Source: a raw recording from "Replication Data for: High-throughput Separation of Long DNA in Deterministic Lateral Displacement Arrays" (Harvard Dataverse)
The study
The authors pump purified, dye-stained DNA through PDMS micropillar arrays with slightly shifted rows. Particles above a critical size should be pushed sideways by the pillars, while smaller ones follow the flow. They vary DNA length, concentration and pressure. There are no cells or enzymes; transport is passive.

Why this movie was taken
It is one of a set at different pressures and two concentrations, made to measure where DNA leaves the array. This is phage T4 DNA (166 kbp) at the lower concentration, 2.3 µg/mL, in 5x TE with 3% beta-mercaptoethanol and Pluronic, at 100 mbar (about 640 µm/s in the gaps). Grey is widefield fluorescence of YOYO-stained DNA; pillars are unstained (pitch about 18 µm, gaps 2.8 µm, row shift 1/50). Sample enters along one side beside DNA-free buffer; this is the outlet region. Flow is inferred to run bottom to top. 10x, 1.6 µm/pixel; 220 consecutive frames, 101.7 ms apart (100 ms exposure), 48.84-71.12 s of a 120 s recording; flow start unknown. DNA crosses several pillar pitches per frame, so moving DNA is blurred and apparent pattern motion may be aliased. Contrast is fixed, with gamma 0.7 and slight smoothing.

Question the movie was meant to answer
Where across the array width does the DNA exit at this pressure and concentration, and how does that position behave over time?

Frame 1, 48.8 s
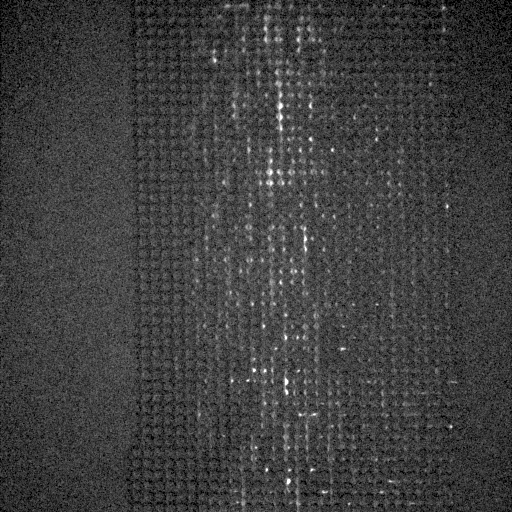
Stained T4 DNA molecules are leaving the pillar array in a broad, uneven band. Each molecule should be a flexible coil: at 166 kbp, a relaxed coil is roughly 3 µm across, about as wide as a gap, and its stretched contour exceeds 50 µm. The standard rigid-sphere estimate for this geometry puts the critical size near 0.6 µm, so intact coils should be bumped sideways by one fiftieth of a pitch per row. Coils are not rigid, though. At about 640 µm/s, shear in the gaps probably deforms them faster than they relax, which may weaken or alter displacement. At 2.3 µg/mL the solution is probably below coil overlap, so molecules should act mostly independently.

The array is already carrying DNA. Signal is densest in the central channels, weaker toward one wall, and nearly absent beside the opposite wall, where unstained pillars stand out dark. Flow-aligned streaks fit fast molecules smeared over one exposure. Brighter clusters spanning several neighbouring gaps suggest locally uneven DNA density, while compact spots and short transverse streaks could be DNA held on pillars. One frame cannot separate stuck from moving DNA, or show whether the exit position is steady, so the following frames must test both.

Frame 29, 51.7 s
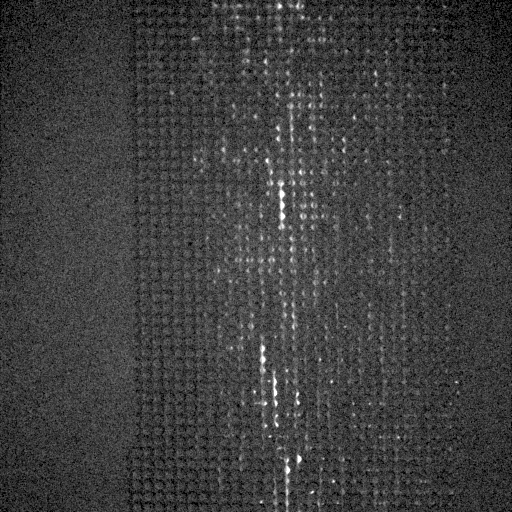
The DNA keeps leaving through the same central channels, so over these 3 s the exit position is steady, although the DNA occupying it is constantly replaced. The weaker population toward one wall persists, and the channels beside the opposite wall stay nearly empty.

Most of the compact spots and short transverse streaks that I suggested might be held DNA have gone, so few molecules are firmly stuck. The brightest streak in the central channels now spans four to five rows, roughly the distance one object would cover in an exposure at the gap speed. Its beads repeat row by row, probably because DNA dwells longer in the slower, wider spaces between rows than in the gaps. Its brightness suggests more than one molecule, such as a clump, but partial stretching could also lengthen it. The multi-gap clusters also come and go, consistent with uneven DNA density carried through, though frame spacing is too coarse to follow one.

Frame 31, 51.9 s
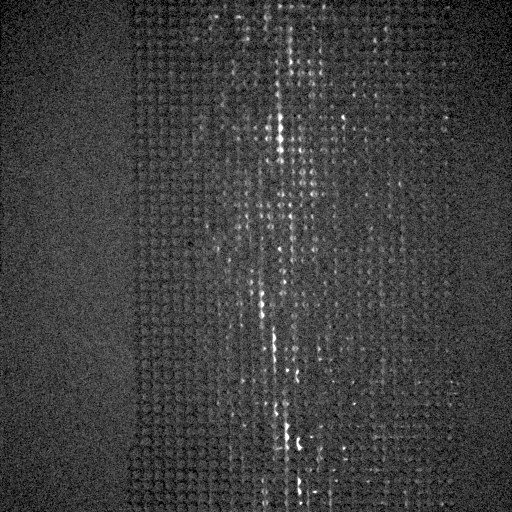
Over these 0.2 s the T4 DNA moves downstream at unequal speeds. The brightest object in the central channels advances about six rows, roughly 500 µm/s, near the gap speed. It keeps its brightness and length, which fits a coherent clump or entangled group. Other bright streaks further upstream cover about three to five rows.

Some multi-gap clusters keep a recognisable arrangement and advance only about one row per frame, near 180 µm/s. That corrects my earlier claim that they could not be followed, although aliasing remains possible. They are not unusually slow: with round pillars about 15 µm across, fluid slows in the wide spaces between rows, so I estimate its average over a full pitch at only about 225 µm/s. The fast streaks must therefore ride near mid-channel. Crescent-shaped DNA upstream creeps less, hugging pillar edges; perhaps it lingers in slow fluid or drags briefly on pillars without sticking.

The followed streaks stay in their own channels, as bumping predicts, but a zigzagging molecule would switch only about once in fifty rows, so this cannot settle the mode. The exit position has not shifted.

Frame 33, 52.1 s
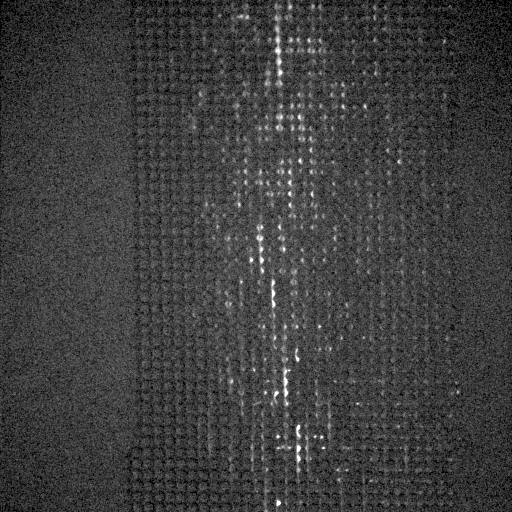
The T4 DNA keeps separating into fast and slow travellers within the same channels. The downstream bright object heads for the outlet at about 600 µm/s, close to the gap speed, while three bright objects in neighbouring channels upstream make only two to three rows per frame, roughly 400 µm/s. Thin, faint streaks near the upstream end run nearly as fast as the leader, and their dimness suggests single molecules.

The multi-gap clusters and some isolated bright spots again advance about one row per frame. Exposure fills almost the whole frame interval, so faster DNA should smear across several rows; these compact spots therefore make aliasing less likely. Since this is close to the fluid's estimated average pace, such DNA needs no special hold; it probably just travels off the fast mid-channel line. Crescent-shaped DNA moves at a similar pace or slower without stopping, and a faster streak closes on one in its channel; brief drag on pillars may add to the slowest cases.

Followed objects keep to their slightly tilted channels, and the exit band stays put.

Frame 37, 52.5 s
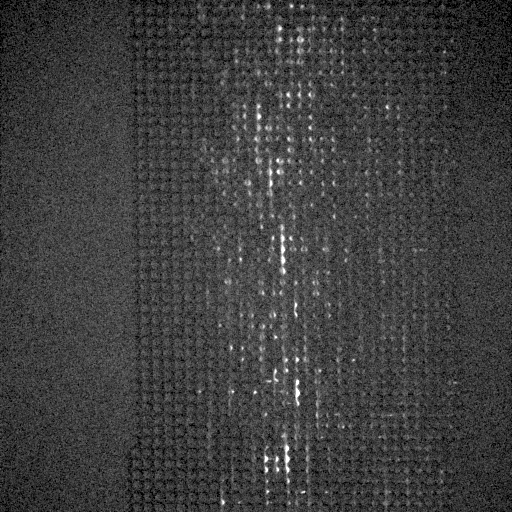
The T4 DNA now reorders along the flow: fast objects overtake slow ones without leaving their channels. The former leader has exited. Three bright streaks behind it sustain about 2.5 to 3 rows per frame (roughly 450 to 550 µm/s), and the fastest passes a crescent in the neighbouring channel that makes only one row. Another streak in the crescent's channel also manages little more than one row and shortens, as less smear at low speed would produce.

A second crescent creeps about half a row per frame and has a short transverse strand, suggesting brief drag on a pillar. Depth may matter too, since DNA near the floor or ceiling would sit in slower fluid; widefield imaging cannot tell.

Behind them, a new bright group spans three neighbouring channels, probably several molecules arriving together. Over about twelve rows the followed streaks drift sideways by roughly a quarter pitch, matching the pillar tilt, which is compatible with bumping but too short to exclude zigzagging. The exit band remains central.

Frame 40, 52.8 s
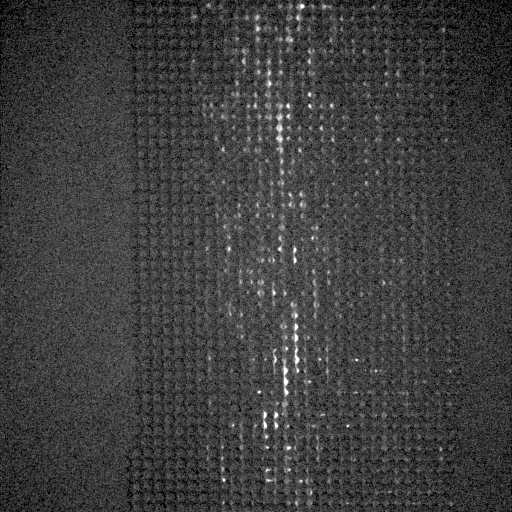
The T4 DNA group that entered across three channels is coming apart, so its members were not one entangled object. The member in the most central channel makes about 2.6 rows per frame (450 µm/s) and draws level with the creeping crescent, while its two neighbours make little more than one row and stay side by side. Speed again depends on each molecule's local path, perhaps its depth or contact with pillars.

The streak that had shortened is now lengthening to five or six rows: its front gains about two rows per frame, its rear only one. Successive positions overlap too much for motion blur alone, so probably a stretching molecule or a small clump is being drawn out by flow while its rear lags.

Further downstream, the fast streak averages about 650 µm/s and reaches slower DNA in its own channel, where their signals overlap without visible blockage. The exit band remains central.

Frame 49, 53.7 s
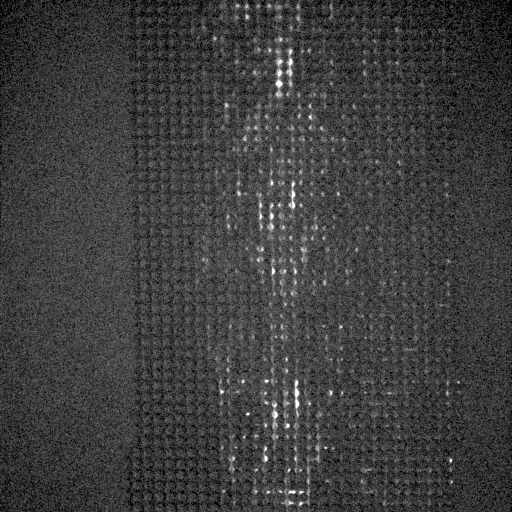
The stretched T4 DNA streak now separates, which favours several molecules or a loose clump over the single stretching molecule I also considered. By 53.1 s its front runs beside the fast streak in the neighbouring channel, leaving a smaller piece behind. The side-by-side fast pair then holds about three rows per frame (560 µm/s) almost to the outlet. The piece left behind starts near one row per frame and speeds up to about two, so whatever slowed it is temporary, perhaps pillar drag or slower fluid.

The two slower members of the three-channel group stay level, and now average about two rows per frame (roughly 370 µm/s).

The fast streak crosses about 27 rows and shifts sideways by roughly 0.6 pitch, following the pillar tilt without a channel switch. This supports bumping more than the earlier short tracks did, but is still less than one 50-row period. Fresh bright DNA enters the same channels upstream, so the exit band remains central and is fed in pulses.

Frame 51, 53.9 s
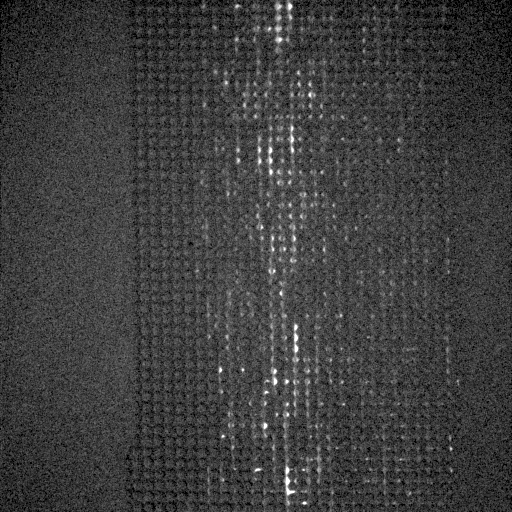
The T4 DNA keeps leaving through the central channels, and fast DNA is closing on slower DNA ahead. A broad cluster spanning several gaps keeps its arrangement and advances one row per frame, while three neighbouring streaks behind it make about 2.5 to 2.8 (roughly 450 to 510 µm/s). The space between them shrinks from about three rows to less than one, without visible slowing of the streaks. The slow cluster is therefore not an obstruction; its DNA probably travels in slower fluid nearer pillars, floor or ceiling.

The side-by-side pair reaches the outlet, but its rear now makes only about two rows per frame. Its earlier pace has not held at the trailing end, perhaps because some molecules lag and the group is drawn out.

Upstream, short transverse strands keep nearly the same rows for a frame, then largely clear as bright DNA arrives beside them. This fits brief draping over pillars, although fresh DNA replacing it could look the same. The exit band remains central.

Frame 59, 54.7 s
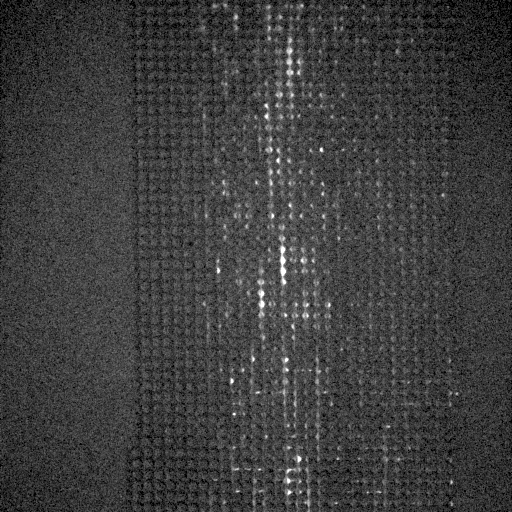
The T4 DNA keeps leaving through the central channels, and fast DNA now fully overtakes slow DNA. The brightest streak from the upstream end makes about 2 rows per frame at first, then nearly 3 (roughly 350 rising to 490 µm/s). It starts about five rows behind a slower streak two channels away (about 1.4 rows per frame), draws level by 54.4 s and finishes three to four rows ahead. It also passes a slow multi-gap cluster advancing about one row per frame, without slowing, which strengthens the case that such clusters do not obstruct flow.

Another streak nears the outlet after about 25 rows at roughly 550 µm/s, shifting about half a pitch. That matches the pillar tilt and again fits bumping without settling it.

Upstream, short transverse strands recur in one row from about 54.3 to 54.7 s, thinning out as faster DNA passes. They are probably molecules briefly draped on pillars, though replacement by fresh DNA cannot be excluded.

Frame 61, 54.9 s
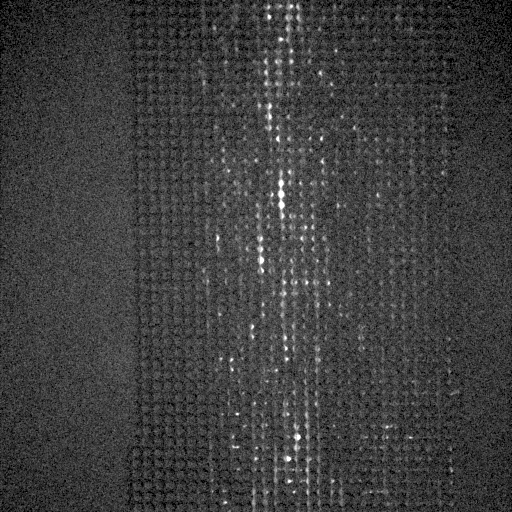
The T4 DNA leader now holds a steady speed instead of accelerating further. The brightest central streak advances three rows in each frame (about 540 µm/s), keeping its four-bead length, so this compact group is not visibly being drawn out. The slower streak two channels away has picked up from about 1.4 to 2 rows per frame (roughly 350 µm/s), yet falls from three or four rows behind to five or six. The multi-gap cluster behind them still makes about one row per frame with its arrangement intact.

In the weaker population toward one wall, a short transverse strand, a compact spot and a small tilted strand each stay in the same row across these 0.2 s. Freely carried DNA would have moved several rows, so these are probably molecules slowed in the narrow space between successive pillars. They could be draped on a pillar, or passing sideways from one channel to the next; fresh DNA replacing them could look similar. Similar strands nearer the central channels mostly clear, so holding there seems brief. The exit band remains central.

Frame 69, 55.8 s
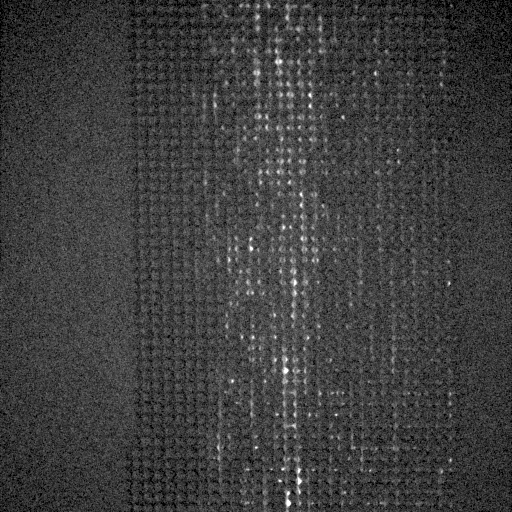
The T4 DNA now leaves less as compact streaks and more as a diffuse sheet across several central channels. The bright leader keeps a little over three rows per frame (about 590 µm/s) and exits, so even this compact group travels near the gap speed.

The slower streak two channels away lengthens and breaks up: its front quickens to about three rows per frame while its rear lags at one to two. That again suggests several molecules on paths of different speed rather than one stretched coil. A slow multi-gap cluster follows at one to one and a half rows per frame, but it loosens, so its earlier fixed arrangement does not last. Spreading of this kind probably turns incoming pulses into steadier output.

In the weaker population toward one wall, most of the strands that looked held have cleared, so any pillar holding there probably lasts under a second. New bright DNA enters the same central channels upstream, and the exit band has not shifted.

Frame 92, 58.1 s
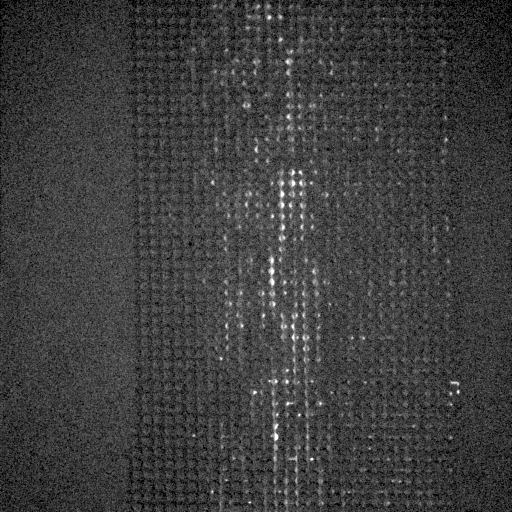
The T4 DNA still leaves through the central channels, but in distinct pulses, so the diffuse stretch at 55.8 s was not a lasting change to steadier output. Mixing smooths these pulses only partly: by 58.1 s a dense group spanning three channels is well inside the array, while DNA ahead of it at the outlet is sparse.

Two bright objects enter neighbouring channels around 57 s about two rows apart. Matched by channel and order, the leader goes from roughly 420 to 540 µm/s and the follower from about 260 to 420 µm/s, so by 58.1 s about eight rows separate them. Both speed up, and their lag grows; perhaps each leaves slow fluid or brief pillar contact at a different time.

Against the wall beside the weaker population, DNA creeps round the wall side of an outermost pillar. It stretches into the space upstream of that pillar at 57.5–57.8 s, sits behind it as two spots at 57.9 s, and by 58.1 s forms a bracket reaching into the space downstream. That is one row in about half a second, so the DNA is dragging on the pillar or moving through nearly still fluid at the wall, not firmly hooked.

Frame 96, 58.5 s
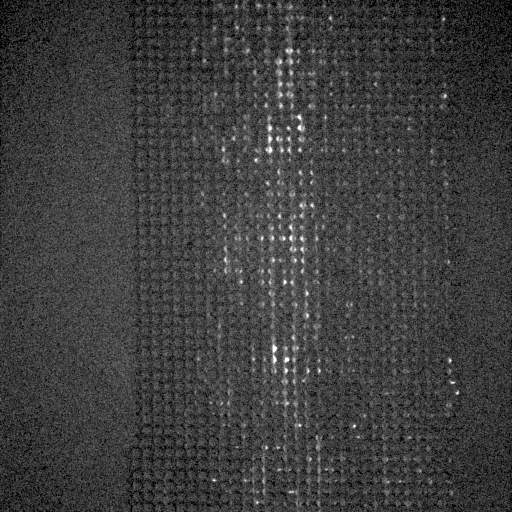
Against the wall, the T4 DNA that crept round the outermost pillar now slips back into the stream. Its front emerges into the wall channel at 58.3 s and by 58.5 s reaches two to three rows further downstream, while bright DNA remains beside the pillar. Flow is probably pulling the leading arm out; the string's length, about three pitches or 50 µm, suits one largely stretched T4 molecule, though several molecules in file remain possible. Rounding this one pillar has taken about a second, against about 0.1 s for DNA at the average pace.

The dense three-channel group splits. Two neighbouring channels advance about 2.7 rows per frame (490 µm/s), while the third makes little more than one (about 220 µm/s). The follower behind them, which had been lagging, quickens to about 550 µm/s and draws level with that slow member from roughly eight rows back. Path-dependent speed thus keeps reshaping each pulse along the flow, while its DNA stays within the central exit band.

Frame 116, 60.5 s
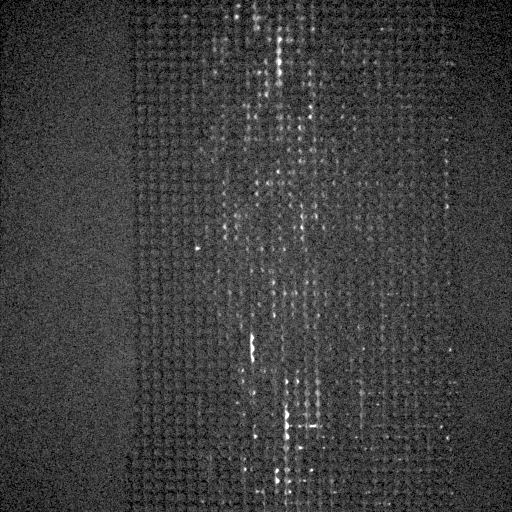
The T4 DNA still leaves through the central channels in pulses. The dense group split at 58.5 s clears the outlet, sparser DNA follows, and new bright objects enter upstream in the same channels.

The brightest of these enters by 59.2 s at about 350 µm/s, then quickens to roughly 600 µm/s and nears the outlet. Two later arrivals still make only about 300 µm/s upstream. Several followed objects have now sped up this way, perhaps as clumps align with the flow or leave slow fluid beside pillars. The brightest one also lengthens from about two or three rows to four or five, which greater smear at higher speed could explain without stretching. Over about 37 rows it shifts sideways by roughly 0.6 pitch without a visible channel switch, the longest support for bumping yet, but still short of a 50-row period.

At the wall-side pillar, dimmer spots keep appearing in the same two places until about 59.9 s, after the bright string has left. Either a trailing part of the first DNA lingers, or further molecules take the same slow path; their repeated return to one pillar favours a local feature of the wall flow.

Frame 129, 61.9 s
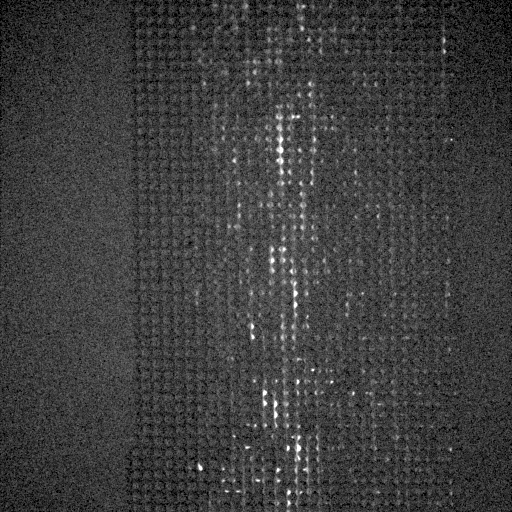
The T4 DNA keeps leaving through the central channels, but individual speeds now change both ways, so the general speed-up suggested at 60.5 s was too simple. Of the two bright upstream streaks then visible, the leader averages about 2.9 rows per frame (500 µm/s) until it nears the outlet at 61.5 s. The other slows from about 1.75 to between one and one and a half rows per frame, then recovers to roughly 2.7 (480 µm/s) by 61.9 s while lengthening. Drifting in depth, or brief pillar contact, could cause such a reversible slowdown. The leader shifts about half a pitch over 26 to 28 rows, again compatible with bumping.

The transverse strand spanning about three channels upstream leaves its row within 0.2 s, so it was released or merely passing.

At the band's edge toward the nearly empty wall, a compact bright object creeps at about 0.7 rows per frame (120 µm/s). It is perhaps a dense clump squeezing through gaps or rubbing pillars. Fresh DNA enters the central channels upstream, continuing the pulses.

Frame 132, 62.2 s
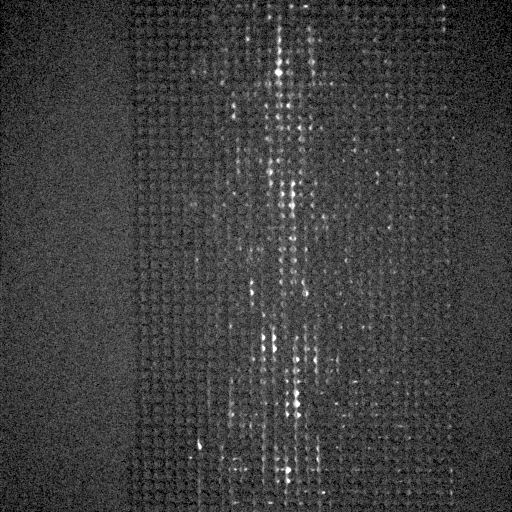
T4 DNA keeps leaving through the central channels while its speed differences reshape the pulse. The downstream leader holds about 2.6 rows per frame (460 µm/s), and the streak behind it makes about three, slowly closing in from a neighbouring channel.

Upstream, two bright objects in adjacent channels come level: one makes two rows per frame throughout, while its neighbour starts at one and then matches it. A brighter object behind them likewise goes from about one row per frame to two, and its signal lengthens, as greater smear or clump spreading would produce.

The compact object beside the nearly empty region still creeps at 0.7 rows per frame, changing between a drop and a crescent without stopping. Faint streaks, probably single molecules, run past it at about three rows per frame, one in the adjacent channel. Broadly sluggish flow there is therefore unlikely; this DNA is probably a clump rubbing pillars, or lies near the floor or ceiling. The exit band has not shifted.

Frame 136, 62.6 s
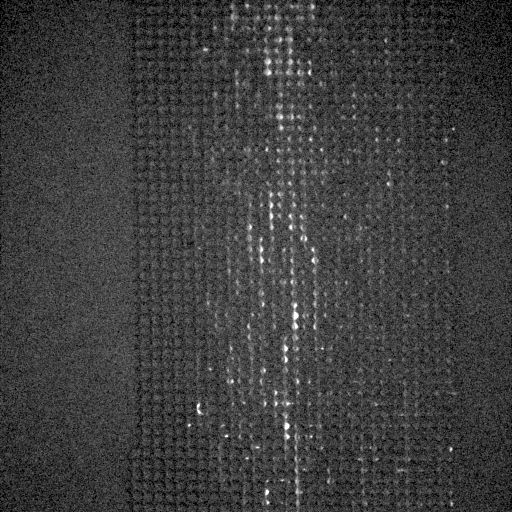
T4 DNA that had come level separates again, so matched speeds between neighbouring channels are temporary. Of the upstream pair that drew level, one keeps two rows per frame (350 µm/s) while the other quickens from two to three (530 µm/s), opening a three-row lead by 62.6 s. The brighter object behind them holds about two rows per frame but leaves a neighbour that makes only about 1.25. Its front thins into a faint string ahead of a compact rear, which favours clump spreading over smear alone. The next bright object creeps steadily at one row per frame.

At the edge of the weaker population, a short transverse strand stays put from 62.2 to 62.5 s and is gone by 62.6 s, probably DNA held briefly on a pillar. The compact object beside the nearly empty region still creeps, at about 0.8 rows per frame, and curls into a crescent, suggesting a deformable clump moving around pillar edges. The previous leader exits, and the exit band remains central.

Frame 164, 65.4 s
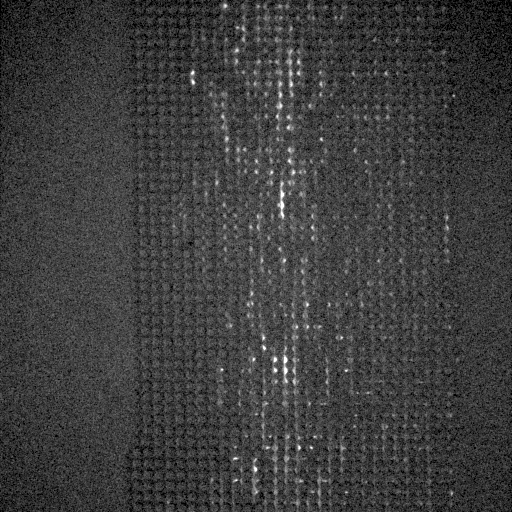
A compact T4 DNA clump beside the nearly empty region works itself free of whatever slowed it. It creeps at about 0.7 rows per frame until 63.5 s, holds roughly 1.2 until 64.9 s, then reaches about 1.5 (about 270 µm/s), nearing the outlet. Changing speed without losing compactness argues against size-limited squeezing through the gaps as the sole cause of its slowness. Fading pillar contact or drift away from the floor or ceiling is more likely. It switches between crescent and two-row drop without visibly shedding pieces, so its molecules seem well entangled, unlike the loose groups that split earlier.

From 62.6 s it crosses about 30 rows and shifts sideways by roughly 0.6 pitch along the pillar tilt, with no channel switch. That is compatible with bumping, but it describes a clump, and so near a wall that slants with the pillars the fluid itself may partly follow the tilt.

Against the opposite wall, a small compact spot, probably DNA, creeps only about three rows in these 2.8 s (roughly 20 µm/s), the slowest moving object here; it probably hugs the wall.

Central channels keep delivering pulses, with likely matched streaks near 450 to 500 µm/s. The main exit band remains central.

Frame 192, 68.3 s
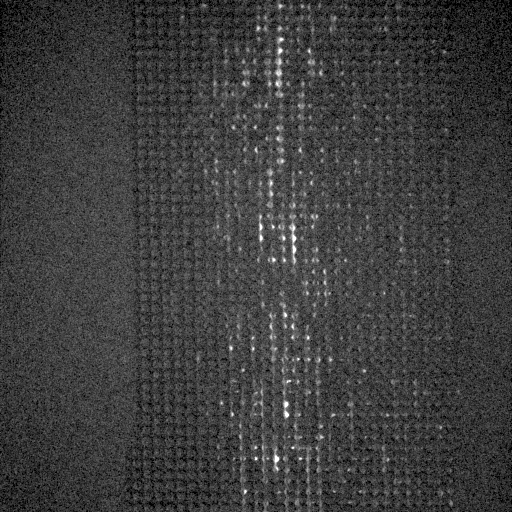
The compact T4 DNA clump reaches the outlet by 65.9 s and then exits, without rejoining the central band. It averages only about 1.1 rows per frame (190 µm/s) over its last rows, so my earlier reading that it had worked itself free was too strong; whatever slowed it, perhaps pillar contact or depth, still acted. Over its whole visible path of about 42 rows it shifts 0.8 pitch, exactly with the tilt, the longest track yet in one channel.

The spot creeping along the opposite wall also quickens, to about 50 µm/s, and reaches the outlet near 68.1 s after about six seconds in view.

The central channels then carry mostly dimmer, diffuse DNA until another bright pulse enters around 66.8 s. Matched by channel and order, its leader makes about 2.6 and then 3 rows per frame (460 rising to 535 µm/s), nearing the outlet at 68.3 s. Two streaks three channels apart follow nearly level, speeding up from about 1.6 to 2.4 rows per frame (280 to 430 µm/s), so separate channels can briefly share a pace.

The leader shifts sideways by about half a pitch over 25 rows, along the pillar tilt. That is compatible with bumping, but less than a 50-row period. The main exit band remains central.

